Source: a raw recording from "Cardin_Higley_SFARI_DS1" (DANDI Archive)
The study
MeCP2 regulates gene expression; its loss causes Rett syndrome and its excess causes MECP2 duplication syndrome. The authors used widefield calcium imaging in awake, head-fixed mice to compare large-scale neocortical activity in control, MeCP2 knock-down and MeCP2 overexpression animals.

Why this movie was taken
It is one excerpt of many recordings, not chosen for what it shows. Female mouse 115, CRISPR MeCP2 knock-down; no stimulus is listed. The dorsal neocortex, both hemispheres, is seen from above. GCaMP brightens with pooled neural activity; each pixel pools many cells. The authors corrected for blood-flow effects, but changes along the midline and rear veins are likely residual blood signal, and mottling is noise. Left: fluorescence, fixed contrast. Right: change from each pixel's mean in this clip, -2.5% (black) to +2.5% (white), smoothed, with dim and noisy pixels damped. The 200 frames cover 0 to 59.7 s, about 0.3 s apart, each averaging 3 raw frames (10 Hz). Wheel speed is 0 cm/s throughout; face movement stays low (about 7 to 22 on a 0 to 100 session scale, 2 s means). Motion and bleaching were not corrected in making the clip. Scale not recorded; the picture may be rotated or mirrored.

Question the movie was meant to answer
Does fluorescence change across the neocortex while the mouse is not running and, if so, where, when and how alike in the two hemispheres?

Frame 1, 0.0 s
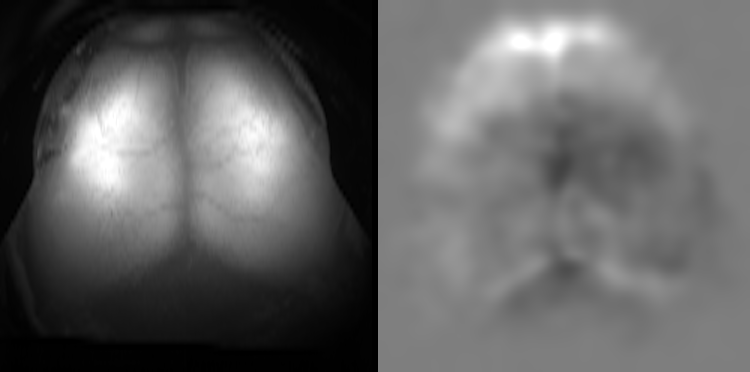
The dorsal neocortex of an awake, resting mouse is seen from above: the frontal poles lie next to the small olfactory bulbs, motor and somatosensory areas occupy the middle, and retrosplenial and visual areas reach the angled rear margin. GCaMP in the cortical cells binds the calcium that enters during firing, so each pixel reports pooled spiking and synaptic activity, slowed by the sensor. In other work, quiet mice show spontaneous waves and patches shaped by thalamic input, corticocortical loops and arousal-related neuromodulators, often mirrored across the hemispheres through the callosum. MeCP2 binds methylated DNA and tunes neuronal gene expression, so knocking it down could alter excitation, inhibition and this coordination; one animal without a control cannot show that.

The cortex starts in an uneven state. Frontal and anterolateral areas on both sides sit above their clip averages, while central and medial parietal areas sit slightly below, more so in the hemisphere with the dimmer resting fluorescence. The front-to-back pattern is thus roughly bilateral but imperfectly matched. The strongest signal, at the extreme frontal edge, may include vessel signal or movement, and the midline and rear-margin bands are probably blood. The bright lateral resting fluorescence probably reflects expression and illumination, not activity alone.

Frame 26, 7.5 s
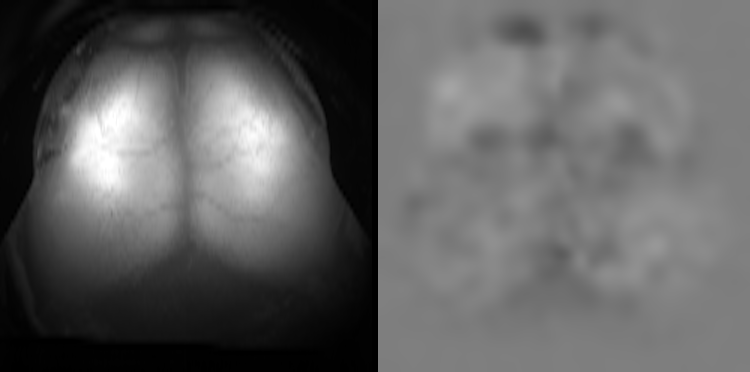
The resting cortex passes through several quick swings, and posterior areas of both hemispheres then fire a first, moderate burst. The opening frontal activity collapses into a broad dip by 0.6–0.9 s, returns in frontal and anterolateral areas at 1.5–2.1 s and fades by 2.4 s. At 3.6 s these areas are raised again, more strongly in the hemisphere with brighter resting fluorescence. At 4.2 s parietal and visual areas rise to about +1.7% on both sides, above the frontal areas at about +1.1%, and the rise is nearly gone by 4.8 s. The midline brightens less than this cortex, so neurons firing nearly together are the likelier source. Shared thalamic or neuromodulatory drive plus callosal coupling could produce the match without running; in paired barrel-cortex recordings, callosal coupling was seen only in quiet wakefulness (PMC8253780).

The midline and rear veins are dark through 2.7 s and much darker at 5.7–6.3 s, when fine side branches also appear, then recover by 7.2 s. That vessel-shaped change is probably residual blood absorption, so the cortical dimming of up to 1% at 5.7 s is weak evidence of neuronal silence. The extreme frontal edge switches from high to low by 3.6 s while the adjacent cortex stays raised, so vessel signal is likely there.

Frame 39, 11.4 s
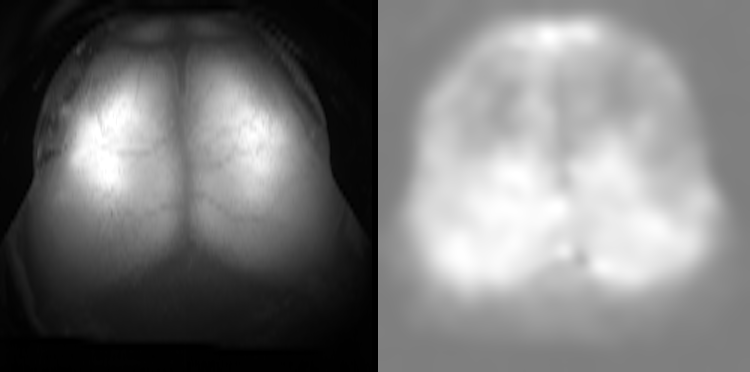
The posterior cortex of both hemispheres has entered a strongly active state, the largest rise so far. At 10.8 s most of the cortex sits near or slightly below average; at 11.1 s visual and parietal areas are already at +1.1 to +1.8% while anterolateral cortex is flat, and by 11.4 s they exceed +2% on both sides, with frontal and anterolateral areas at about half that. Many posterior neurons probably fired nearly together, letting calcium in faster than the sensor clears it. The close bilateral match suggests shared thalamic or neuromodulatory drive, reinforced by callosal axons. The mouse is not running, but its face moves more in this 2 s period (22) than in the ones before it (13–17), so a whisker or facial twitch could accompany the burst; in other mice such twitches at rest raise cholinergic and noradrenergic axon activity (PMC10238096).

Weaker activity preceded it: a diffuse rise at 9.3–9.6 s, then paired parietal patches that peak at +1.3% at 9.9 s, as anterolateral areas dip, and fade by 10.5 s. These look like separate small events rather than one travelling wave, because the signal dropped again before the surge.

The midline and rear veins darken at 8.1–8.4 s and the midline again at 10.2–10.8 s, probably from blood. The surge fills broad areas rather than vessels, favouring neural activity, although its bright frontal and lateral rim may include blood.

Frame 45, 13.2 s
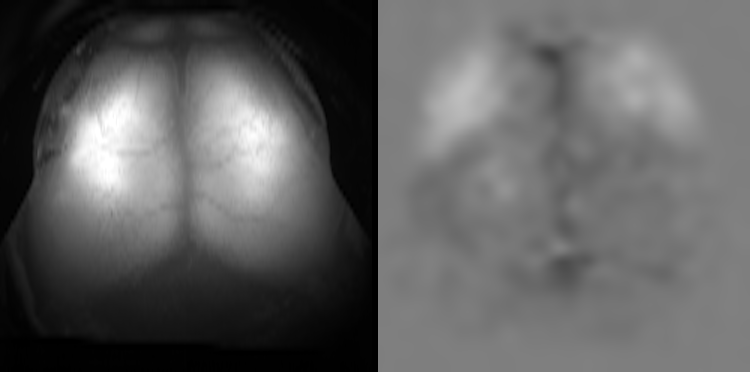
The posterior surge ends quickly, and the cortex hands over to a smaller anterolateral event. Retrosplenial, parietal and visual signal falls from above +2% to about +1.4% by 11.7 s, leaving a more even, raised state across both hemispheres, and to about +0.4% in parietal cortex by 12.3 s. Firing probably stopped nearly together, letting the cells pump calcium out and GCaMP dim, so the surge was a brief synchronous burst rather than a sustained state.

At 12.3–12.6 s matching anterolateral bands, probably motor and orofacial somatosensory cortex, dip below average while posterior cortex, most of all visual, stays raised. By 13.2 s anterolateral cortex has rebounded above average on both sides and most other areas sit near or slightly below it. This bilateral reversal suggests that front and rear areas can be driven separately, perhaps through suppression then rebound, without running.

The rear veins and midline stay light through 12.9 s, then darken by 13.2 s, probably from blood. The extreme frontal signal becomes paired dark spots at 12.3–12.6 s, beside the olfactory bulbs. There the rostral rhinal veins ring the bulbs and join the front of the superior sagittal sinus (PMC4466257), so blood is the likeliest source, with bulb activity possible.

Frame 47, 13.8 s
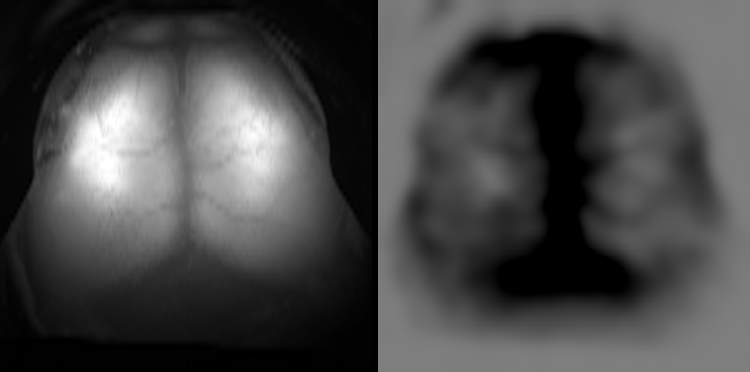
The brain's large surface veins, rather than its neurons, probably dominate this interval. The anterolateral rise has gone by 13.5 s, while the midline darkens along its whole length. By 13.8 s that band has widened and joined dark frontal and rear margins, all beyond the -2.5% limit. This follows the superior sagittal sinus, the frontal veins and the transverse sinuses, and short side notches resemble draining veins. Extra blood absorbing light and escaping correction is the likeliest cause.

Such a rapid onset suggests a venous pressure change, perhaps from bracing or altered breathing. The vessels do not shift measurably sideways, so a lateral brain movement cannot explain it; movement in depth is not excluded. Increased blood flow after the 11.4 s surge could contribute, since blood volume in awake mouse cortex lags local firing by about 1.2 s (PMC7758068), but it should not appear this steeply along the great veins.

Most cortex on both sides also falls below average, by 1–2%, with central and parietal patches less affected. Some neurons may have quietened after the anterolateral event, but blood contamination prevents reading this as widespread silence.

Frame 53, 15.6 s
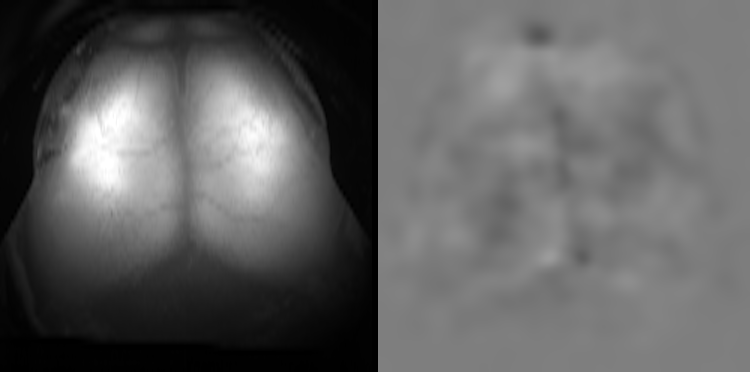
The venous disturbance clears within about 1.5 s, and both hemispheres settle near their clip averages. The midline sinus and rear veins stay beyond -2.5% through 14.1 s, narrow at 14.4 s and have mostly gone by 15.0 s, as if excess blood drained once venous pressure normalised. Faint uneven traces stay along the midline and at the rear junction, probably as the vessels return to their usual filling; the vessels do not shift measurably sideways.

The cortex follows a different course: it becomes more evenly dim on both sides at 14.4 s, just as the sinus signal shrinks. By 14.7 s posterior and medial areas have largely recovered, while matching anterolateral areas, probably motor and orofacial somatosensory cortex, remain more than 1% low and recover mostly by 15.0 s. This area-shaped, bilateral lag strengthens the case for some neuronal quietening after their 13.2 s event, although slower-clearing tissue blood could contribute.

By 15.6 s only a weak frontal rise remains, barely above the mottling, so no new event is clear.

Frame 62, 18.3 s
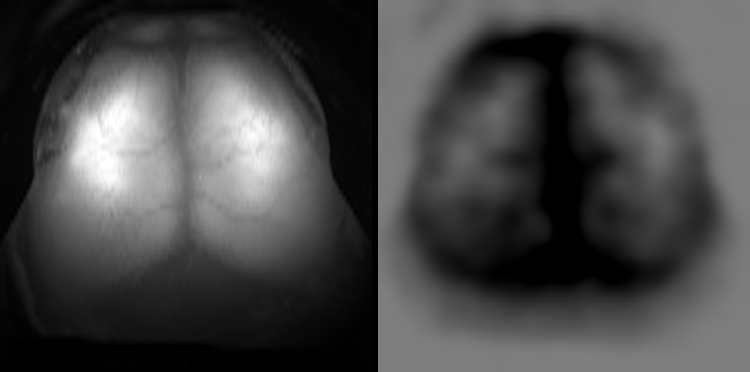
Neural activity and a venous disturbance repeat, in the same order, the sequence seen at 12.3–13.8 s. Anterolateral areas, probably motor and orofacial somatosensory cortex, dip on both sides at 16.2 s; by 16.5 s parietal and posterior cortex are mildly raised behind them. The pattern then reverses: lateral patches rise at 16.8 s, and a broader frontal and anterolateral rise follows at 17.4 s while posterior areas sit slightly low. This second bilateral switch strengthens the idea that front and rear areas can be driven separately.

The sinuses begin darkening before that rise ends, at 16.8–17.4 s, then deepen abruptly between 18.0 and 18.3 s, beyond -2.5% and with more of the posterior cortex and rim dark than at 13.8 s. Bracing or a breath could link motor activity to venous filling, but two pairings do not establish cause. The vessels again show no measurable sideways shift. The posterior dimming at 18.3 s is therefore probably mostly blood, not neuronal silence.

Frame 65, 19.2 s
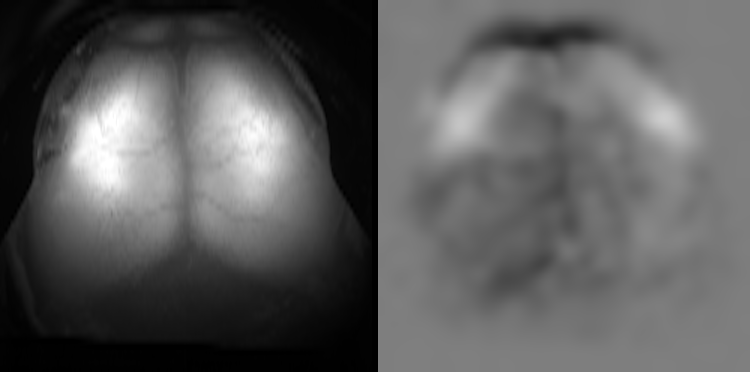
The venous disturbance drains away, and anterolateral cortex becomes active in both hemispheres as the rest returns towards average. At 18.6 s the midline sinus is still beyond -2.5% and the cortex has dimmed further. By 18.9 s the sinus has shrunk to a thin line and the rear veins have mostly cleared, while both hemispheres stay evenly low. As at 14.4 s, this lag fits slower-clearing tissue blood, perhaps with some neuronal quietening.

By 19.2 s paired anterolateral bands, probably motor and orofacial somatosensory cortex, rise well above average, by about 0.8% on each side, while posterior areas stay near or slightly below it. Their area shape and bilateral match favour nearly synchronous firing, perhaps tied to a small facial movement or shared thalamic drive; rebound after quietening is a guess. At about 15 s these areas instead stayed low after the veins cleared, so venous recovery does not set their activity. The frontal margin over the bulbs remains dark, probably from blood in the veins that ring them.

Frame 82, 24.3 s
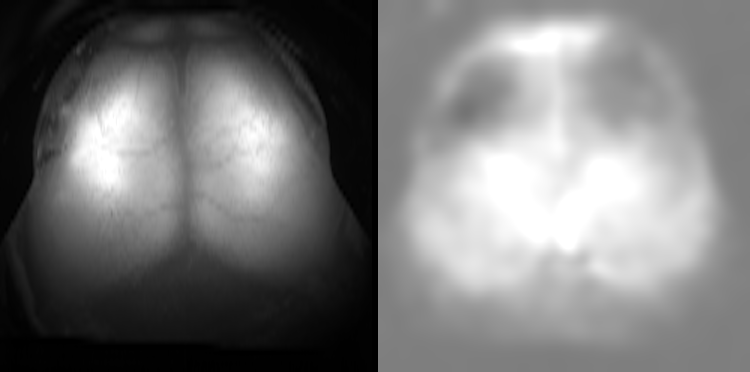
The posterior cortex fires another strong bilateral burst, about 13 s after the one at 11.4 s and about as extensive. Both hemispheres are broadly dim at 22.8–23.4 s and near average at 23.7 s. At 24.0 s parietal cortex is already raised; by 24.3 s central parietal and retrosplenial areas reach +2.5%, and visual and lateral areas are strongly raised. Cores of anterolateral cortex, probably motor and orofacial somatosensory, stay near average on both sides, lower in the brighter-resting hemisphere, so the rear can be recruited without them. The near-matched onset suggests shared thalamic or neuromodulatory drive plus callosal coupling, without running; face movement is again slightly raised (18, after 11–16). The light frontal midline and bulb margin may include blood.

Beforehand, the anterolateral event has ended by 19.5 s. A lateral frontal patch rises at 20.4 s, mainly in the dimmer-resting hemisphere, so the two sides can differ. The sinuses cycle dark at 19.8–20.4 s, light at 21.0–21.9 s, then strongly dark at 22.5–23.4 s, probably from changing blood content. Midline darkening also preceded the first strong burst, but the episodes at 13.8, 18.3 and 20.1 s led to none, so venous filling alone is an unlikely trigger.

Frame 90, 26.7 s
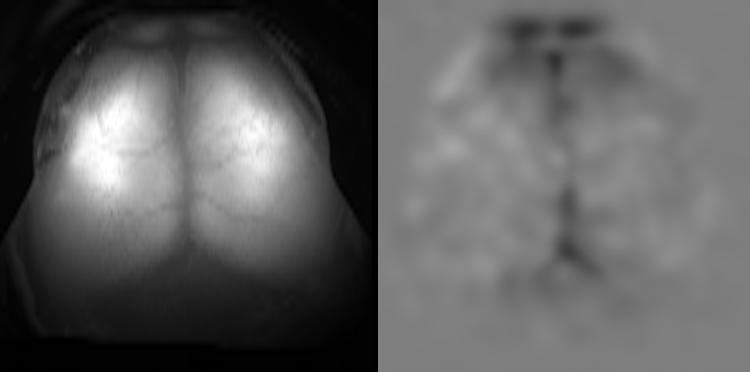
The strong posterior burst ends about as quickly as the one before it, and anterolateral cortex, probably motor and orofacial somatosensory, then quietens in both hemispheres. Parietal signal falls from +2.5% to about +1.6% by 24.6 s, holds near that at 24.9 s and drops to +0.3% by 25.2 s, consistent with firing that stopped almost together. Anterolateral areas, which took little part in the burst, dip to -0.5% on both sides at 25.2 s, shrink laterally at 25.5 s and recover by 25.8 s. They dip while the veins are light, so venous darkening cannot explain them; reduced firing is likelier. By 26.1 s a modest rise follows, mainly along frontal, lateral and posterior areas of the brighter-resting hemisphere. A similar dip followed the 11.4 s burst by about 1 s, but the rebound then was bilateral and anterolateral, so a matched rebound is not an obligatory consequence.

The sinuses stay light through 25.8 s, then the midline and rear junction darken by 26.7 s, with the bulb margin darkening first. The 11.4 s burst had a similar light-to-dark venous sequence, so delayed blood flow may contribute, although earlier venous episodes without bursts show another cause is needed.

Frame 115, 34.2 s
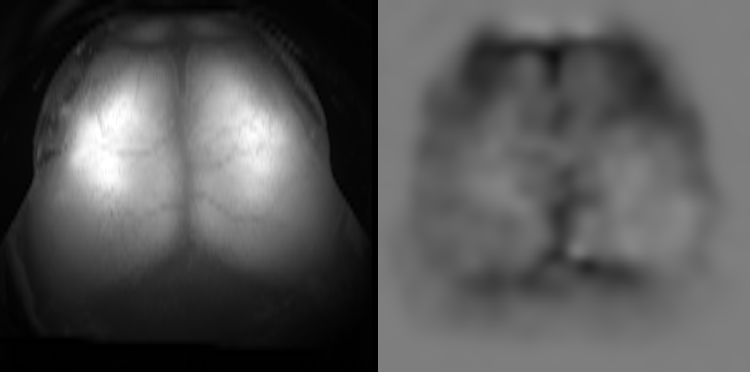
The anterolateral cortex, probably motor and orofacial somatosensory, alternates between quiet and active without another posterior burst. It dips in both hemispheres at 31.2 s, by about 1.5% while posterior cortex falls less, and stays low through 31.8–32.1 s as the rear veins lighten, so reduced firing is likelier than blood. It is raised on both sides at 32.4 s, but at 33.0 s mainly in the brighter-resting hemisphere, showing that the hemispheres can differ despite their usual coupling. Both hemispheres dim broadly at 33.3–33.9 s. By 34.2 s frontal and anterolateral areas remain more than 1% low on both sides, while central and posterior areas have returned to near or slightly below average, most fully in the dimmer-resting hemisphere. Front and rear thus recover separately, although dark frontal veins probably deepen the latest dip.

Before this, both hemispheres and the sinuses darken together at 27.3–27.6 s and return to average by 28.2 s. They darken again, more strongly, at 28.8–29.1 s, when an anterolateral patch in the dimmer-resting hemisphere is spared. Because veins and cortex dim together, blood is the likelier main cause, with some neuronal quietening possible. The sinuses turn light from 29.7 s and peak at 30.3 s with a modest broad cortical rise, probably as blood drains, then darken partly by 34.2 s.

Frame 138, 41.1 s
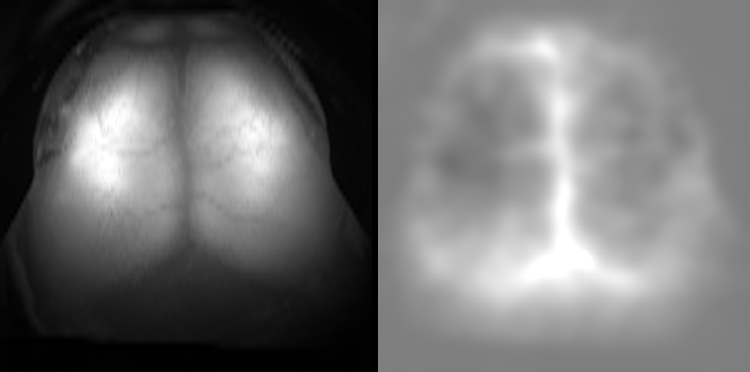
The anterolateral network fires again in both hemispheres, then both hemispheres dim broadly and the sinuses lose blood signal. Anterolateral and lateral areas first fall, to -1.7% in the brighter-resting hemisphere and -1.2% opposite at 35.1 s, while the rear veins stay near average, so reduced firing is likely; lateral areas are still low at 35.4 s. At 36.6–36.9 s patchy frontal and lateral rises accompany matched posterior dips, which begin while the veins are near average. At 37.2 s the whole cortex dims with the sinuses, posterior areas most. By 37.8 s strong, mirrored anterolateral bands appear, probably motor and orofacial somatosensory cortex, about +1.3% on each side, beside slightly low medial posterior cortex. This again shows front and rear areas driven separately. The bands are gone by 38.4 s, then return more weakly at 38.7–39.0 s.

At 39.9 s both hemispheres are almost evenly low while the sinuses are only modestly darker, so some neuronal quietening may join tissue blood. By 41.1 s the midline and transverse sinuses reach or exceed +2.5%, probably as absorbing blood drains. The light posterior rim merges with these veins and parietal cortex is raised only by about 0.6%, so this is not clearly another posterior burst; visual activity could contribute.

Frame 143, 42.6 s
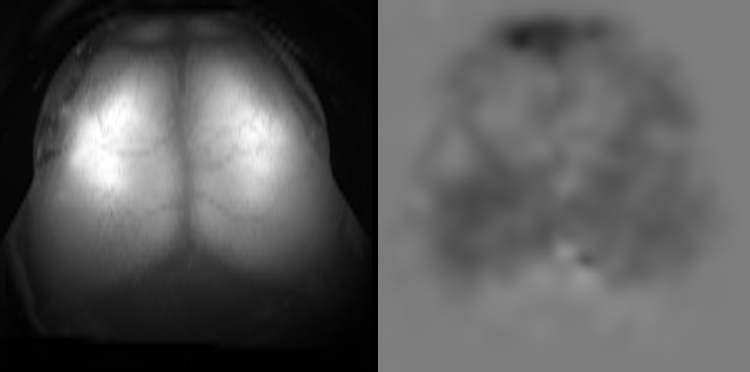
The sinuses refill with blood while both hemispheres slide from mildly raised to broadly dim. At 41.4–41.7 s the sinuses remain near or beyond +2.5% and the cortex rises by about 1%, most along its outer rim. With no focused parietal or retrosplenial peak, this supports the earlier reading that no further posterior burst occurred. A lateral frontal band, probably orofacial somatosensory cortex, outlasts the rise in the dimmer-resting hemisphere at 42.0 s, so some local firing may be mixed in.

The sinus signal then collapses over about 0.9 s, from above +2% at 41.7 s to slightly below average at 42.6 s. The cortex falls with it: parietal and lateral areas are back to average or faintly low by 42.3 s, and at 42.6 s most cortex is 0.3–0.7% low, deepest in posterolateral areas of the brighter-resting hemisphere. Because veins and cortex fall together, returning blood probably accounts for much of this dip, with some reduced firing possible where it is deepest. The olfactory bulb margin has been falling since 40.8 s, while the sinuses were still rising, so the veins around the bulbs or bulb activity follow a separate course.

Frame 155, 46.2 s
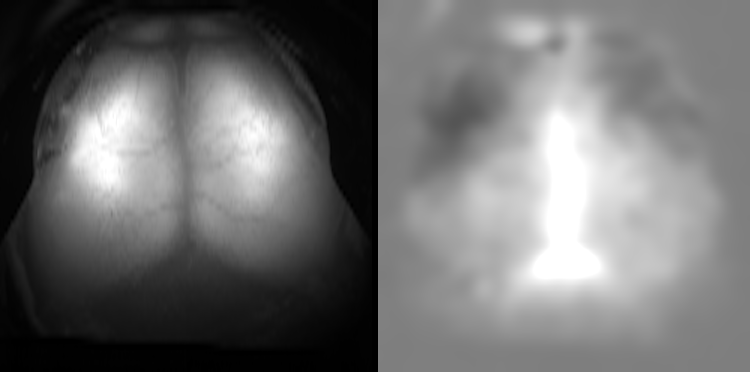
Both hemispheres sink into one of the clip's deepest broad dips, recover, and then split into a raised rear and a quiet front as the sinuses clear. The dip spreads from 43.2 s and is deepest at 43.8 s over posterior and lateral cortex, about -1.5%, with anterolateral cores partly spared. The midline darkens no more than the cortex beside it. Earlier dark episodes, as at 18.3 and 29.1 s, made the sinuses stand out strongly; here they do not, so sinus filling alone is a poor explanation. Some shared neuronal quietening is possible, perhaps a low-arousal pause, with tissue blood the alternative. At 44.7 s the pattern shifts: anterolateral areas reach their low, about -1.3% on both sides, as the midline and rear veins return towards average, so some firing there probably fell later.

Cortex nears average by 45.6 s as the midline and rear veins lighten. By 46.2 s they pass +2.5%, probably as absorbing blood drains. Parietal areas rise 1.5–1.9% and visual areas less on both sides, but the rise is strongest beside the sinus and fades laterally, so blood clearance probably contributes much of it and firing is uncertain. Anterolateral areas, probably motor and orofacial somatosensory, do not follow that trend, staying near average or low, more so in the brighter-resting hemisphere, so reduced firing is likely there.

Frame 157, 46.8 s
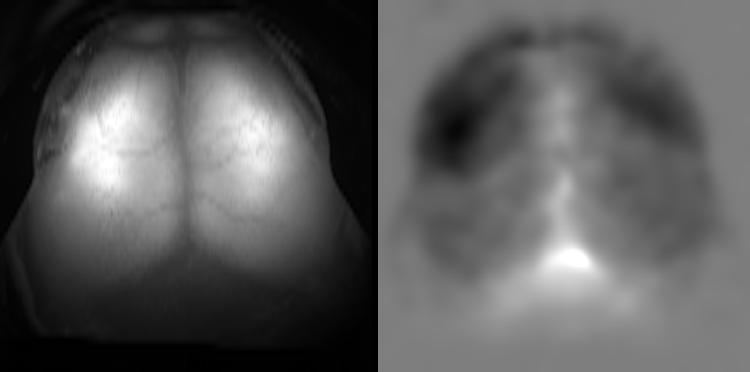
The anterolateral cortex, probably motor and orofacial somatosensory, quietens further on both sides while the rest of the cortex slips below average. The two bands deepen through 46.5 s, and by 46.8 s the one in the brighter-resting hemisphere nears -2.5%, with a shallower mirror-image band opposite. The midline and rear junction are still light, so sinus filling cannot explain the dips. Reduced firing is likelier, perhaps from withdrawn thalamic drive or local inhibition, though tissue blood could add to it.

The posterior cortex follows a different course. Its moderate rise has mostly gone by 46.5 s and is slightly reversed by 46.8 s, just as the midline signal falls by half and then further, leaving mainly the rear sinus junction light. This shared, rapid fall strengthens the view that the 46.2 s posterior rise was more blood change than firing. The bulb margin turns from light to dark only by 46.8 s, again on its own schedule.

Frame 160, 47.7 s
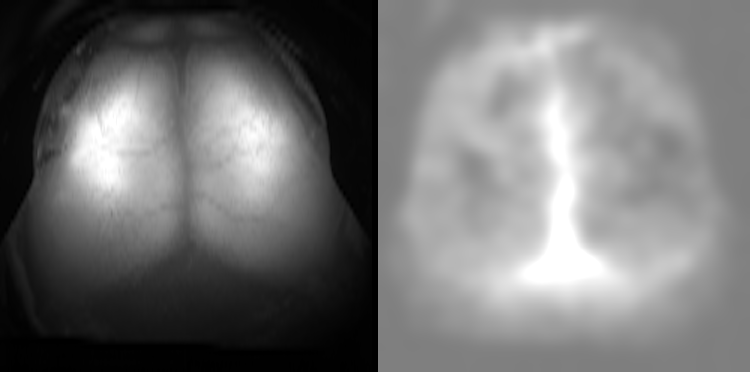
The anterolateral cortex, probably motor and orofacial somatosensory, recovers from its quiet spell as the sinuses lose absorbing blood again. The paired dips shrink through 47.4 s, lasting longest in their lateral cores, and by 47.7 s these areas have risen to about +1%, level with the rest of the cortex. Firing probably resumed in both hemispheres, but without the separate rebound bands seen at 19.2 or 37.8 s.

The midline, at its weakest at 46.8 s, brightens along its length from 47.1 s and reaches about +2.5% by 47.7 s, while the rear junction stays light throughout. Two such peaks within 1.5 s suit venous pressure changes, perhaps from breathing, better than activity-driven blood flow, which lags firing by about 1.2 s in awake mice (PMC7758068). The vessels show no measurable sideways shift.

Visual and posterolateral cortex edges up at 47.4 s, then nearly all the cortex rises modestly by 47.7 s, most along its outer rim and in the frontal part of the brighter-resting hemisphere. The bulb margin lightens with it. As at 41.4 s, no parietal peak stands out, so blood clearance probably contributes alongside any shared firing.

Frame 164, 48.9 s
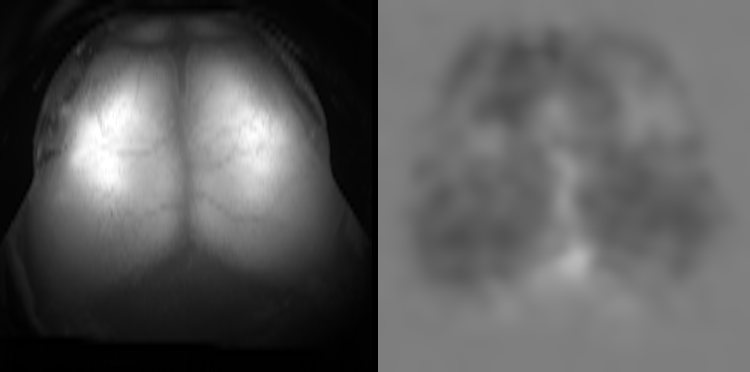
The cortex loses its modest shared rise almost at once, and a small anterolateral event then appears over a dim background. By 48.0 s both hemispheres have dropped to average or slightly below as the midline light signal shrinks. This simultaneous fall strengthens the case that blood clearance contributed to the 47.7 s rise.

Posterolateral areas, probably somatosensory and visual, dip further by 48.3 s, most strongly at the side of the dimmer-resting hemisphere, and by 48.9 s on both sides. The midline and rear junction are still mildly light, so sinus filling cannot explain this; some neuronal quietening is likely, with tissue blood possible.

Against that trend, anterolateral patches, probably motor and orofacial somatosensory cortex, rise at 48.6 s, slightly more in the dimmer-resting hemisphere. They suggest brief local firing, weaker than at 37.8 s. By 48.9 s they have mostly faded, while medial frontal cortex dips, more in the brighter-resting hemisphere. Front and rear are now both low, so they are not strictly opposed.

